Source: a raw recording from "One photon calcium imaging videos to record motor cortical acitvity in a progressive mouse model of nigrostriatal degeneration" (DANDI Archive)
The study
MitoPark mice gradually lose their nigrostriatal dopamine neurons. The authors imaged primary motor cortex (M1) repeatedly at several ages, in MitoPark and control mice doing a reach-to-grasp task, to study motor cortical activity and skilled movement as striatal dopamine declines.

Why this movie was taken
It is one of many recordings in that series, not chosen for its content. MitoPark mouse ncb2064, 18 weeks, freely moving; reach times are not given. Viral CaMKII-GCaMP6f in excitatory neurons brightens as calcium rises; the cells are listed as layer 5 corticospinal. One-photon head-mounted microscope, prism lens, side view of M1 opposite the dominant paw. Left: fluorescence with out-of-focus glow; any blood vessels look dark. Right: local dF/F minus its 25 px blur, zeroed at each pixel's 25th percentile, -0.3% (black) to +3.8% (white); active neurons appear as bright spots, but vessel edges can also show. Field-wide changes are removed on the right. Recorded at 20 Hz, 7 raw frames averaged per movie frame (about 0.35 s), so brief events are blurred. The clip is a one-minute excerpt (0 to 59.45 s) of a roughly 20 min recording. No motion or bleaching correction was applied here; scale and orientation are not recorded.

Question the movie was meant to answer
When and where are M1 neurons active during this session, for comparison with other ages and with control mice?

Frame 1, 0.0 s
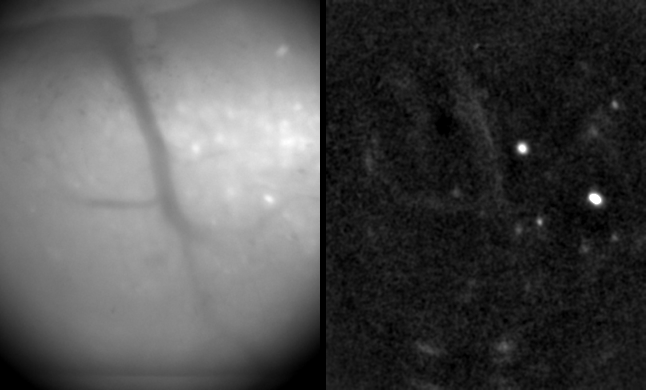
This is primary motor cortex in a MitoPark mouse, where loss of the mitochondrial factor Tfam from dopamine neurons gradually starves the striatum of dopamine. Excitatory neurons, listed as layer 5 corticospinal cells, carry GCaMP6f. When such a cell fires, calcium enters through voltage-gated channels and the indicator brightens within tens to hundreds of milliseconds, then fades over roughly a second as calcium is cleared. Corticospinal cells drive spinal circuits, and cortex also exchanges signals with the basal ganglia, so dopamine loss could alter their firing indirectly through thalamus, or through the loss of cortex's own sparse dopamine input. The recording asks which cells fire, and when.

Activity is sparse now. Two neurons on the brighter side of the large branching vessel are far above their own baselines, so each has probably just fired a burst, or is still firing. A few neighbours show weaker calcium rises, while most of the tissue is near baseline. Resting fluorescence is strongest on that same side, probably reflecting denser or better-focused labelled cells. The tapering vessel, dark because blood absorbs light, is probably a penetrating vessel; the faint streaks along it are more likely vessel-edge signal than neuronal firing. Without reach times, these events cannot be tied to movement.

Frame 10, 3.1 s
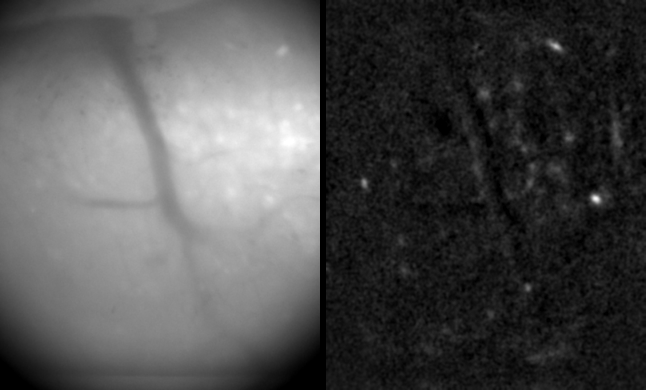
Firing passes between cells rather than rising together. The bright neuron nearest the large vessel fades to a weak signal by about 2.8 s, as expected if its burst ended and pumps and exchangers cleared its calcium. The second bright neuron declines about half as fast and keeps roughly a third of its starting signal at 3.1 s; a single short burst should have faded more, so it probably kept firing at a falling rate, although clipping at the display limit hides its early decline on the right.

Meanwhile a neuron beside the thin lower part of the vessel switches on between 0.7 and 1.0 s, stays bright to about 1.4 s, then fades with a time constant near a second. This fits one burst, though its calcium is not quite cleared by 3.1 s. A cell nearer the top of the field rises more slowly and is still active, as is a weaker one across the vessel.

The weak cluster beside the vessel is less certain. The vessel has paired bright and dark edges at 3.1 s, showing slight tissue movement, which can create false spots. However, several of these sources are already visible at 2.8 s, before that shift, so some are probably weakly active cells.

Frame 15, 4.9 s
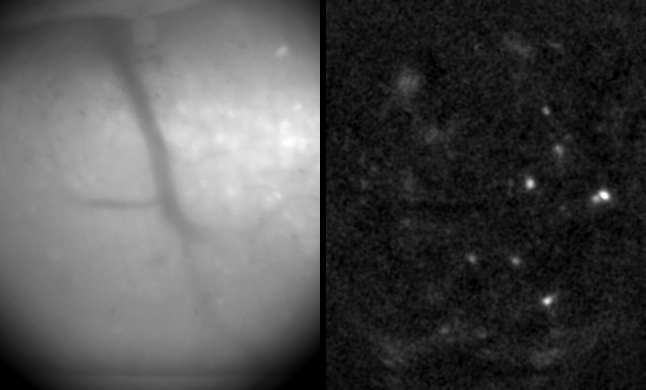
Firing keeps moving to new neurons, most clearly within one touching pair. The neuron still active at 3.1 s dims while its immediate neighbour brightens from 3.5 s and overtakes it by 4.5 s. Both are distinct at 4.2 s, so tissue shift alone does not explain the change. The overlap could reflect shared input, but it does not show that one drives the other.

A neuron beside the large vessel climbs from 3.5 s and stays bright to 4.9 s, probably firing repeatedly. Another beyond the thin lower vessel rises from 3.8 s, joined by weaker cells nearby. Two others, near the top and across the vessel, decay to near baseline by 4.5 s as calcium is cleared.

The paired vessel edges vanish by 3.8 s. Part of the doubtful cluster goes with them, but one of its spots has become the climbing neuron beside the vessel, and two others are still visible at 3.8 s, so movement explains only part of it. The broad glow growing across the vessel from 4.2 s may be out-of-focus cells or neuropil, or a blood-flow change.

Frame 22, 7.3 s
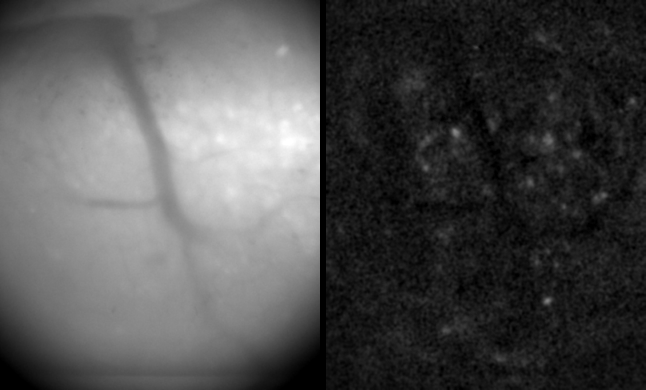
The most active neurons are quieting, and activity becomes weaker and more spread out. The cell beside the large vessel, the brighter member of the touching pair and the cell beyond the thin lower vessel stay bright to about 5.6 s, probably through repeated firing. The first two are dimmer by 6.3 s and all three are weak by 7.3 s, as expected when spiking slows and calcium is cleared. The lower cell holds on longest, so the decline is not fully synchronous.

Other cells join briefly: one near the top is active from 5.2 s to about 6.6 s, and two in the brighter tissue peak near 6.3 s, then fade.

The raw fluorescence of the whole field rises by about 1.4% between 5.2 and 6.3 s and mostly falls back by 7.0 s. This could be a brief rise in the calcium of many out-of-focus cells and processes, or a blood or optical change; the local view on the right removes it. From 6.6 s the vessel shows a bright edge, then turns dark along its length by 7.0 s as the tissue shifts back the other way, so this is mainly brain movement. The weak spots and ring appearing across the vessel are therefore uncertain, but the main decay began before this shift. The broad glow there fades slowly, fitting out-of-focus tissue.

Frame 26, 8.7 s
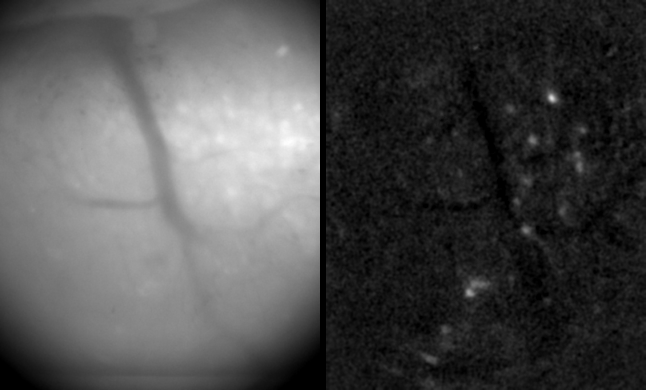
Activity picks up again, but in different neurons, so this is turnover rather than a return of the earlier group. The cell across the vessel that was lit at 7.3 s stays active to 7.7 s and is near baseline by 8.4 s. In the brighter tissue, one neuron peaks near 7.7 s and another near the upper vessel at 8.0 s. Both then fade, as expected when brief bursts end and calcium is cleared. The long-lasting cell beyond the thin vessel finally goes quiet by 8.7 s.

Two new sources appear at 8.4 s and strengthen by 8.7 s: a neuron high in the brighter tissue, and a compact spot with a broader patch beside the thin lower vessel. The second also brightens faintly in the raw fluorescence, which supports a real calcium rise, perhaps in adjacent cells or one soma with its dendrite.

The vessel darkens, fades and darkens again within 0.7 s, so tissue movement probably continues; the spot at its bend and the streaks near the lower margin remain uncertain. The doubtful ring has gone.

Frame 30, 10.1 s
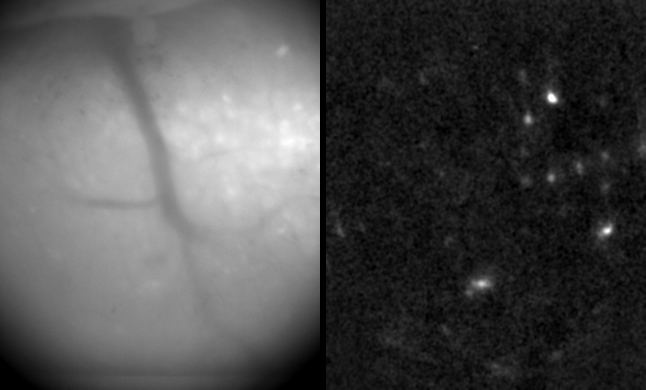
Two kinds of firing now overlap: a few neurons stay active while others switch on and off around them. The neuron high in the brighter tissue stays strongly active throughout and is still near its brightest at 10.1 s. GCaMP6f should fade well within this time after a single burst, so it is probably still firing repeatedly.

Beside the thin lower vessel, the compact spot dims from 9.1 s while its broader neighbour strengthens and holds. This opposite timing favours two separate cells over the soma-and-dendrite reading I offered earlier.

Nearer the middle of the brighter tissue, weaker cells take brief turns: the one closest to the vessel peaks around 9.1 to 9.4 s, its neighbour around 9.4 to 9.8 s. That is too few events to call a travelling sequence. A neuron farther from the vessel climbs steadily from 9.4 s, and another near the sustained cell appears at 9.8 s; both are still rising.

The vessel's dark trace is mostly gone by 9.1 s and its sideways shift has ended, so these later rises occur in steadier tissue. The spot at its bend is still there at 9.1 s and fades over about the next second, the pace of calcium clearance, so it is more likely a weakly active neuron than a movement artefact.

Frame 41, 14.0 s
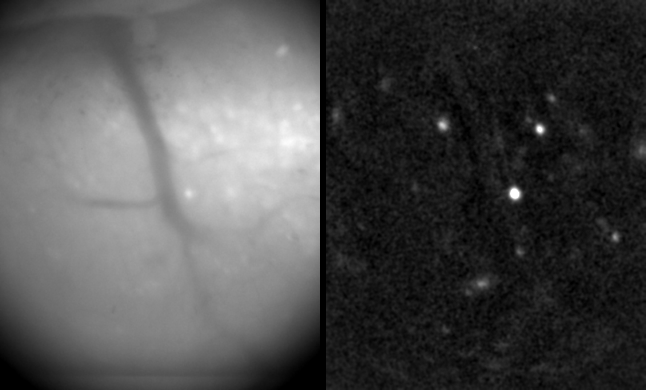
Firing concentrates in one neuron just beside the large vessel. Its calcium rise is faint at 11.9 s, strong by 12.6 s and, in the raw fluorescence, still climbing to about 8% above rest at 14.0 s. A climb lasting about two seconds implies sustained spiking; clipping at the display limit hides it on the right. The vessel's dark trace and bright edge at 12.6 s show brief tissue movement, but this cell outlasts the shift, so its activity is real.

The neuron high in the brighter tissue peaks near 10.5 s and dims from then on, somewhat more slowly than the fastest decays in this field, so its firing probably tapers off. The neuron farther from the vessel is already fading by 10.8 s; a close neighbour replaces it at 13.3 to 14.0 s. The site at the vessel's bend lights again, brightest around 11.5 s and with the tissue steady, supporting a real neuron there.

Two nearby cells are co-active until 13.3 s; then one fades as the other surges. A neuron across the vessel, faintly active since about 10.8 s, strengthens in steps and is bright by 13.6 to 14.0 s, while the pair beside the thin vessel fluctuates but persists.

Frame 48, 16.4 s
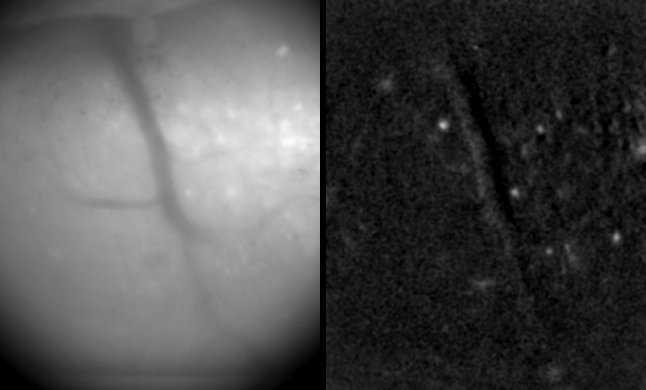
The dominant burst ends, and its calcium is cleared over about two seconds. The neuron beside the large vessel is still very bright at 14.3 s, then falls steadily to about a quarter of its peak by 16.4 s. Its time constant, about 1.3 s, matches the fastest decays of other cells here, so clearance alone can explain the fall once spiking stops. One strongly active neuron higher in the brighter tissue dims sooner and is weaker by 15.4 s, so the two do not switch off together.

Other cells overlap this decline. The neuron farther from the vessel strengthens at 14.3 s, holds to about 15.4 s, then fades. One beside the dimming upper neuron appears at 14.7 s and decays slowly. The neuron across the vessel dips, then brightens again by 15.4 s, suggesting renewed firing, while the pair beside the thin vessel weakens.

Paired vessel edges appear at 16.1 s and intensify at 16.4 s, with mottling across the brighter tissue. This is brain movement, the largest sideways shift so far, so the new spot and streak near the lower vessel are uncertain; the main decays began earlier.

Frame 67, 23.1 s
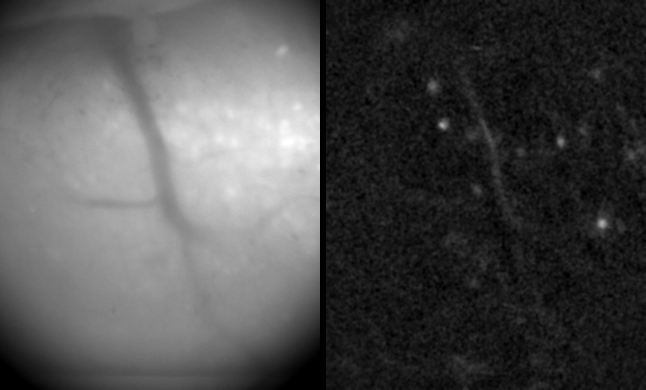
One neuron across the large vessel now dominates, outlasting repeated turnover around it. It is active in every sampled frame, with bouts peaking around 18.5 to 18.9 s and again at 21.3 to 21.7 s after a dip. Since GCaMP6f fades within about a second or two, this cell is probably firing in repeated bouts rather than slowly clearing calcium from one burst.

Most other cells are quiet by 18.5 s, including two near the vessel's side branch that were active at 17.5 s. Activity then returns in different neurons. In the brighter tissue, one neuron is active at 21.0 s and its neighbour, the middle neuron of that tissue, peaks at 21.3 s and is already fading at 22.0 s. A third fires at least three separate times: it is active at 18.9 s, peaks at 20.3 s, falls to a weak signal by 21.7 s and rises again by 23.1 s. Another, lower down, gives one brief transient at 20.6 s.

The paired vessel edges vanish by 17.5 s, but the spot I doubted near the lower vessel remains weakly visible, making real activity more likely. The bright line along the vessel at 23.1 s accompanies a small sideways shift and is not neuronal firing.

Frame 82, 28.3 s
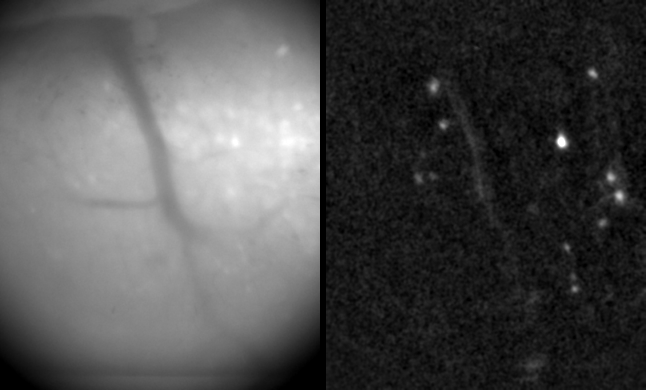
One neuron in the middle of the brighter tissue becomes the strongest source, apparently firing in repeated bouts. It surges at 23.4 s, is much weaker at 24.8 s, surges again by 25.5 s, dips at 26.6 s and is very bright again at 28.3 s. It also stands out in the raw fluorescence at 25.9 and 28.3 s, so tissue movement cannot explain it. The neuron that was bright at 23.1 s falls to less than half by 24.8 s, as calcium is cleared, then recovers by 26.6 to 26.9 s, so it too fires again.

Around it, shorter bursts take turns: a neuron lower in the tissue peaks near 26.6 s, one high up near 27.3 s, and two close neighbours are active by 28.3 s. Small spots below the lower neuron could be other cells or its dendrite. Across the vessel, the neuron that dominated earlier nearly quiets at 25.9 s, then returns by 27.3 s, while its upper neighbour, brightest near 25.5 s, fluctuates separately.

The vessel's bright line lies along one edge at 23.8 s, is gone at 25.9 s and returns along the other edge by 26.6 s as the tissue shifts to and fro, fitting small movement.

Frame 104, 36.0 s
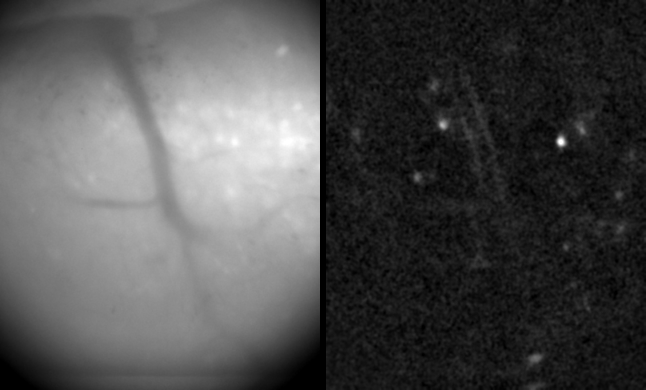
The middle neuron sustains its high activity while its neighbours take turns around it. It is bright at every sampled moment, falls by about two-fifths between 32.2 and 33.9 s, recovers by 34.6 s and is somewhat weaker at 36.0 s. GCaMP6f from one burst would have faded long before, so the cell must have fired repeatedly.

Three other neurons show staggered, longer bouts. In the brighter tissue, the lower of two close neighbours climbs to a peak near 30.1 s, then declines; a cell below them peaks at 31.5 s, stronger than the middle neuron at that moment, and is nearly quiet by 36.0 s. Across the vessel, one neuron surges at 31.8 s, peaks around 32.2 to 33.6 s and wanes, while its upper neighbour fades and returns at 34.6 s. A neuron above the side branch is also active from about 32 to 35 s. This suggests separate drive rather than one shared burst.

Paired vessel edges at 32.2 s come from a sideways shift, so the spot on the vessel's edge at 32.2 to 33.6 s is doubtful. At 36.0 s both edges are bright, with little net shift and the vessel about 5% narrower than usual, which fits slight narrowing, though a focus change could mimic it. By then most cells are weaker, but a faint new source appears beside the middle neuron.

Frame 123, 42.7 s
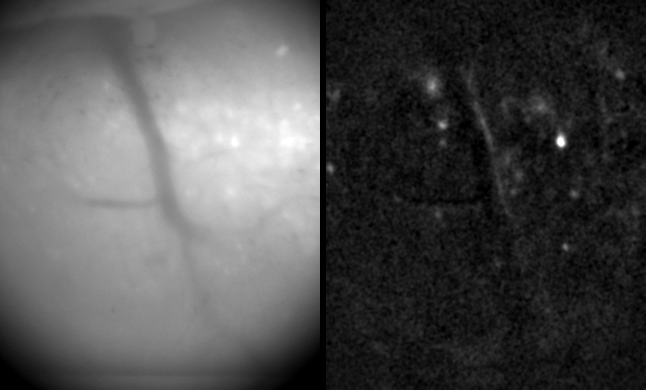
A second neuron, just beside the large vessel, fires a strong bout while the middle neuron's firing waxes and wanes. It is bright by 37.1 s, peaks near 38.5 s at about 7% above rest, stays high at 39.2 s and is weak by 40.6 s. It is the same site that dominated near 14 s, with a similar peak and decay. The middle neuron is low at 37.1 s, recovers by 38 s, then declines from 38.5 s to its weakest point at 41.3 s and surges again from 42.0 s, so the two cells follow different time courses.

Shorter bursts pass through other cells: two close neighbours at 40.6 s, a lower neuron strongest at 40.6 to 40.9 s, then another at 41.6 s that is weak a second later. Thin lines run from two lower neurons, at 37.1 to 39.2 s and at 40.6 s, probably dendrites sharing the calcium rise.

Across the vessel, one neuron stays active to 41.6 s and fades as its upper neighbour brightens. The vessel's bright line and dark side branch at 42.7 s come with a sideways shift of the tissue on both sides, so movement is the simplest cause, leaving the diffuse patches nearby uncertain.

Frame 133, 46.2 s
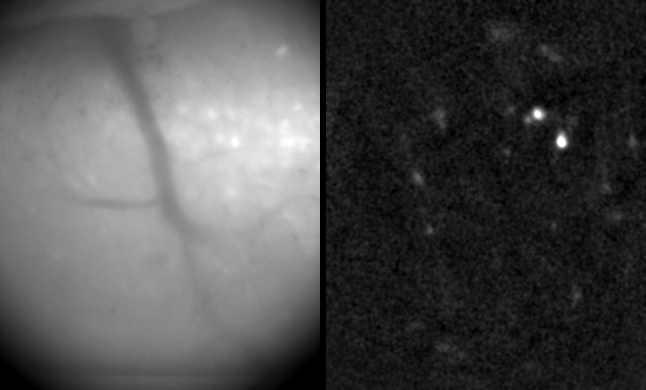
The middle neuron's bout lapses and then restarts, this time with a close neighbour. Its calcium signal is still very high at 43.7 s, falls through 44.4 s to a moderate level at 45.1 to 45.5 s, as expected if spiking slows and calcium is cleared, then surges by 46.2 s. The neighbour, modestly active around 43.4 to 43.7 s and weak at 44.4 s, strengthens from 45.5 s and is very bright by 46.2 s. The near-joint surge could reflect shared input, but one coincidence is weak evidence.

Elsewhere activity is brief. The two cells across the vessel fade by 44.4 s, and others there appear weakly by 46.2 s. Two sources near the large vessel brighten around 45.1 s and are almost gone a second later.

The vessel's bright and dark edges persist to 45.5 s and vanish by 46.2 s, so a sustained tissue shift probably ended. It may have altered the brightness of these cells, but the middle neuron was bright during the shift too, so movement alone does not explain its dip.

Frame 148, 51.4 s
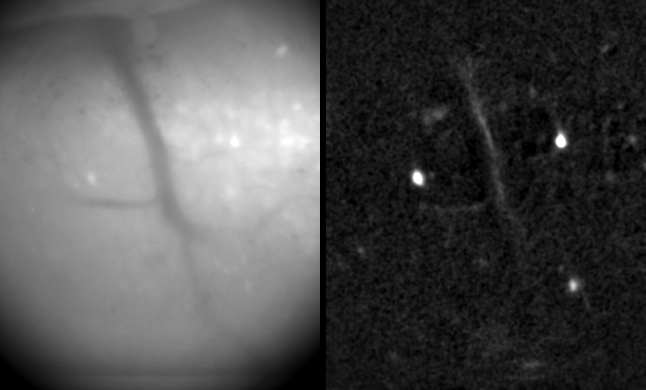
The population becomes more widely active than at any earlier moment, then narrows to a few strong neurons. From 46.9 to 49.0 s many cells on both sides of the large vessel show calcium rises, with up to about 16 sources visible together near 47.6 s, roughly twice the usual number. Several are strong, peaking in turn between 47.6 and 48.6 s. The tissue is steady then, so movement does not create this; it fits shared drive to many cells, but their peaks are staggered. Most are quiet by 50.4 s, as expected when short bursts end and calcium is cleared.

The middle neuron dips at 47.9 s and is very bright again from 48.3 s, so it probably resumed repeated firing. Its close neighbour is already weaker at 46.9 s and does not return, so their joint surge did not become sustained co-activity. Across the vessel, a neuron above the side branch takes part in the population rise, peaking near 48.3 s, dips, then jumps at 49.7 s and climbs to its strongest at 51.4 s. Lower in the tissue, one neuron peaks near 47.9 s and fades before the cell just below it rises.

At 51.4 s the vessel and its side branch brighten along one edge as the tissue on both sides shifts. Movement is therefore the main cause, though slight narrowing may add to it.

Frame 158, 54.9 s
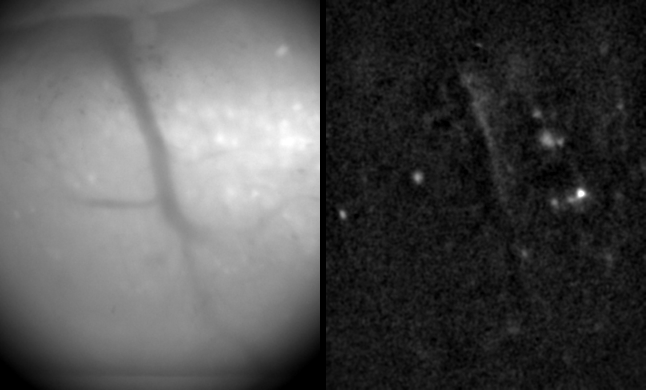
The two dominant neurons wind down and a different set takes over. The middle neuron stays near the display limit to 52.5 s, then falls to about half by 53.9 s and about a quarter by 54.9 s. This is slower than the fastest clearance seen here, so its spiking probably tapers rather than stopping at once. The neuron above the side branch declines more gradually still and is visible at 54.9 s, so it probably also kept firing at a falling rate. Its upper neighbour peaks near 52.5 s and is almost gone by 54.2 s.

As the middle neuron fades, a broader, probably deeper or less focused cell touching it brightens from 53.5 s and overtakes it by 54.9 s. Below them, a short row of sources emerges from 53.9 s, and one becomes the strongest by 54.6 s, also standing out in the raw fluorescence. These may be neighbouring cells or partly one cell's dendrite.

The vessel's bright line does not fade smoothly: it vanishes at 52.8 s, returns at 53.2 to 53.5 s, fades by 54.2 s and returns at 54.9 s, each time as the tissue shifts sideways and back. The neurons' staggered declines run through these shifts without following them, which favours real changes in firing.

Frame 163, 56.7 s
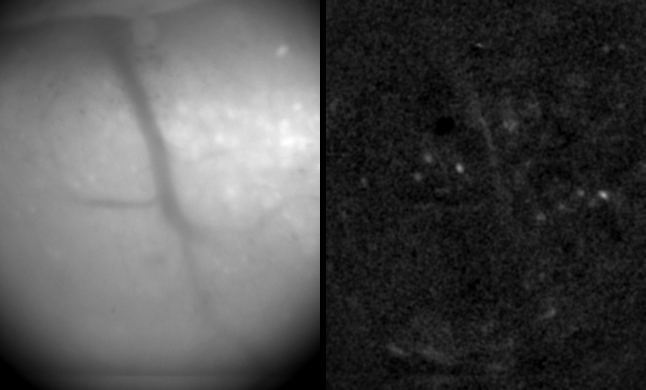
The strong bouts end and weaker firing passes through other neurons, in a loosely ordered way. The strongest cell in the lower row stays bright at 55.3 s, then fades, while its inner neighbour becomes clearer at 55.6 to 56.0 s and an outer one leads by 56.7 s. These different time courses favour separate cells over the shared dendrite I considered. The broad cell and the neuron above the side branch also fade, as spiking slows and calcium is cleared.

Across the vessel, cells turn on from farther away toward it: one is bright at 55.6 to 56.0 s, the next is clearest at 56.0 s, then others at 56.3 and 56.7 s. Successive cells overlap, so this is not one moving object, but a single run could be chance. It begins as the raw fluorescence of the whole field peaks, about 1% up since 54.6 s and back down by 56.7 s, from neuropil calcium, blood or optics.

A round dark patch appears there by 55.6 s and persists. It lies exactly over the neuron across the vessel that fired for much of the recording, whose raw signal is back at its level of the first seconds. The patch therefore marks that cell at rest, below a zero level set while it was usually active, and is not evidence of inhibition.

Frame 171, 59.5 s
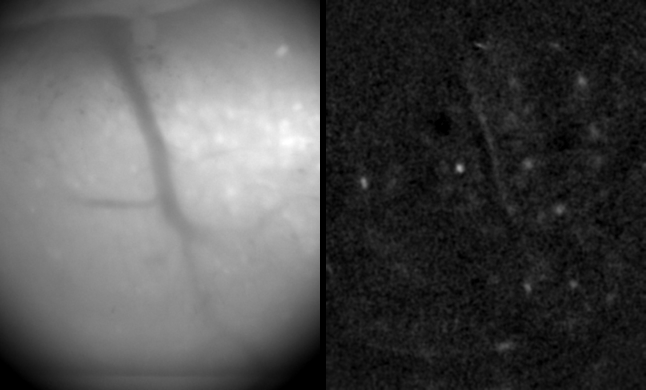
One neuron across the large vessel carries the strongest activity, then firing spreads thinly to several others. This cell, the one nearest the vessel in the previous run, brightens by 57.0 s, stays very bright to 58.4 s and weakens by 59.5 s. Its companions in that run fade by 57.0 s, so it probably kept firing after they stopped. The outer cell of the lower row peaks around 57.0 s and is nearly gone by 59.1 s, as expected during calcium clearance.

In the brighter tissue, a neuron beside the vessel stays weakly active from 57.7 s, while another rises sharply by 58.8 s and is already dimmer at 59.5 s. Others appear higher and lower. At 59.5 s a distant cell across the vessel lights up; it is the cell that began the previous run, now firing again after about three quiet seconds. These separate onsets argue against one shared burst.

The vessel and side branch brighten along one edge at 58.4 to 59.1 s while the tissue around them is shifted, so movement is the main cause. The clip therefore ends with firing still turning over; without reach times or controls, neither movement nor dopamine loss can be assigned as its cause.

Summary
In this cortex, when excitatory neurons, listed as layer 5 corticospinal cells, fire, calcium enters and GCaMP6f brightens. The signal then fades as pumps and exchangers clear the calcium; the fastest decays here have a time constant near 1.3 s, so signals that hold or climb for longer imply repeated spiking.

Activity was mostly sparse and kept moving between cells. Bursts turned over from 0 to 10 s, including a handover within one touching pair (3.5 to 4.9 s). A neuron beside the large vessel then fired strongly (12.6 to 14.3 s) and was largely cleared by 16.4 s; it repeated this near 38 s. Two cells were active far longer. One, across the vessel, fired in bouts from about 11 to 44 s, dominating until about 23 s. The other, in the middle of the brighter tissue, fired in bouts from 21 to 52 s. The widest activity came near 47.6 s, with about 16 sources visible at once. A cell above the side branch peaked at 51.4 s. After 54 s, weaker firing passed through other cells until the end. Small movements of the tissue recurred, but the main rises and decays do not follow them.

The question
The movie answers the question partly. For this minute, it shows when and where the stronger neurons were active: two cells at 0.0 s, different cells at 8.7 s, cells on both sides of the vessel at 23.1 s, two neighbours at 46.2 s, many cells near 47.6 s, and scattered cells at 59.5 s. Weak spots near vessel edges remain uncertain, and brightness does not give spike counts. The clip covers about one-twentieth of the session. With no reach times, and no matched comparison across ages and control mice, it cannot show whether this activity accompanies skilled movement or is altered by dopamine loss.

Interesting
1. Two neurons fired in bouts for about 30 s each while neighbours fired briefly. This could reflect persistent drive, a distinct cell class, or altered excitability; a preprint reports impaired inhibition and excess NMDA receptor activation in M1 pyramidal neurons of MitoPark mice (abstract, PMC13483955). However, in one-minute clips from two control mice the longest unbroken activity was 13 to 14 s, against 17 to 18 s for these two cells, so long bouts are not peculiar to this mouse. I am confident about the bouts, not the cause. Following cells through full sessions with behaviour, across ages and controls, would test this.

2. The dark patch across the vessel, early and late in the clip, is the long-active neuron there at rest. It lies exactly on that cell, whose raw signal is the same at both ends; it looks dark because zero was set while the cell was usually active. Confidence is high. It also means that weak firing in the most active cells is underestimated on the right. A whole-session baseline would correct this.

3. The large vessel's bright lines mostly follow sideways tissue movement, including at 51.4 and 58.4 s. The best candidate for a real diameter change is near 36 s, when both edges brightened, the vessel was about 5% narrower than usual and little net shift remained. Confidence is low because focus changes could mimic it. Measuring vessel diameter with a plasma dye, alongside neuronal calcium and movement, would separate these.

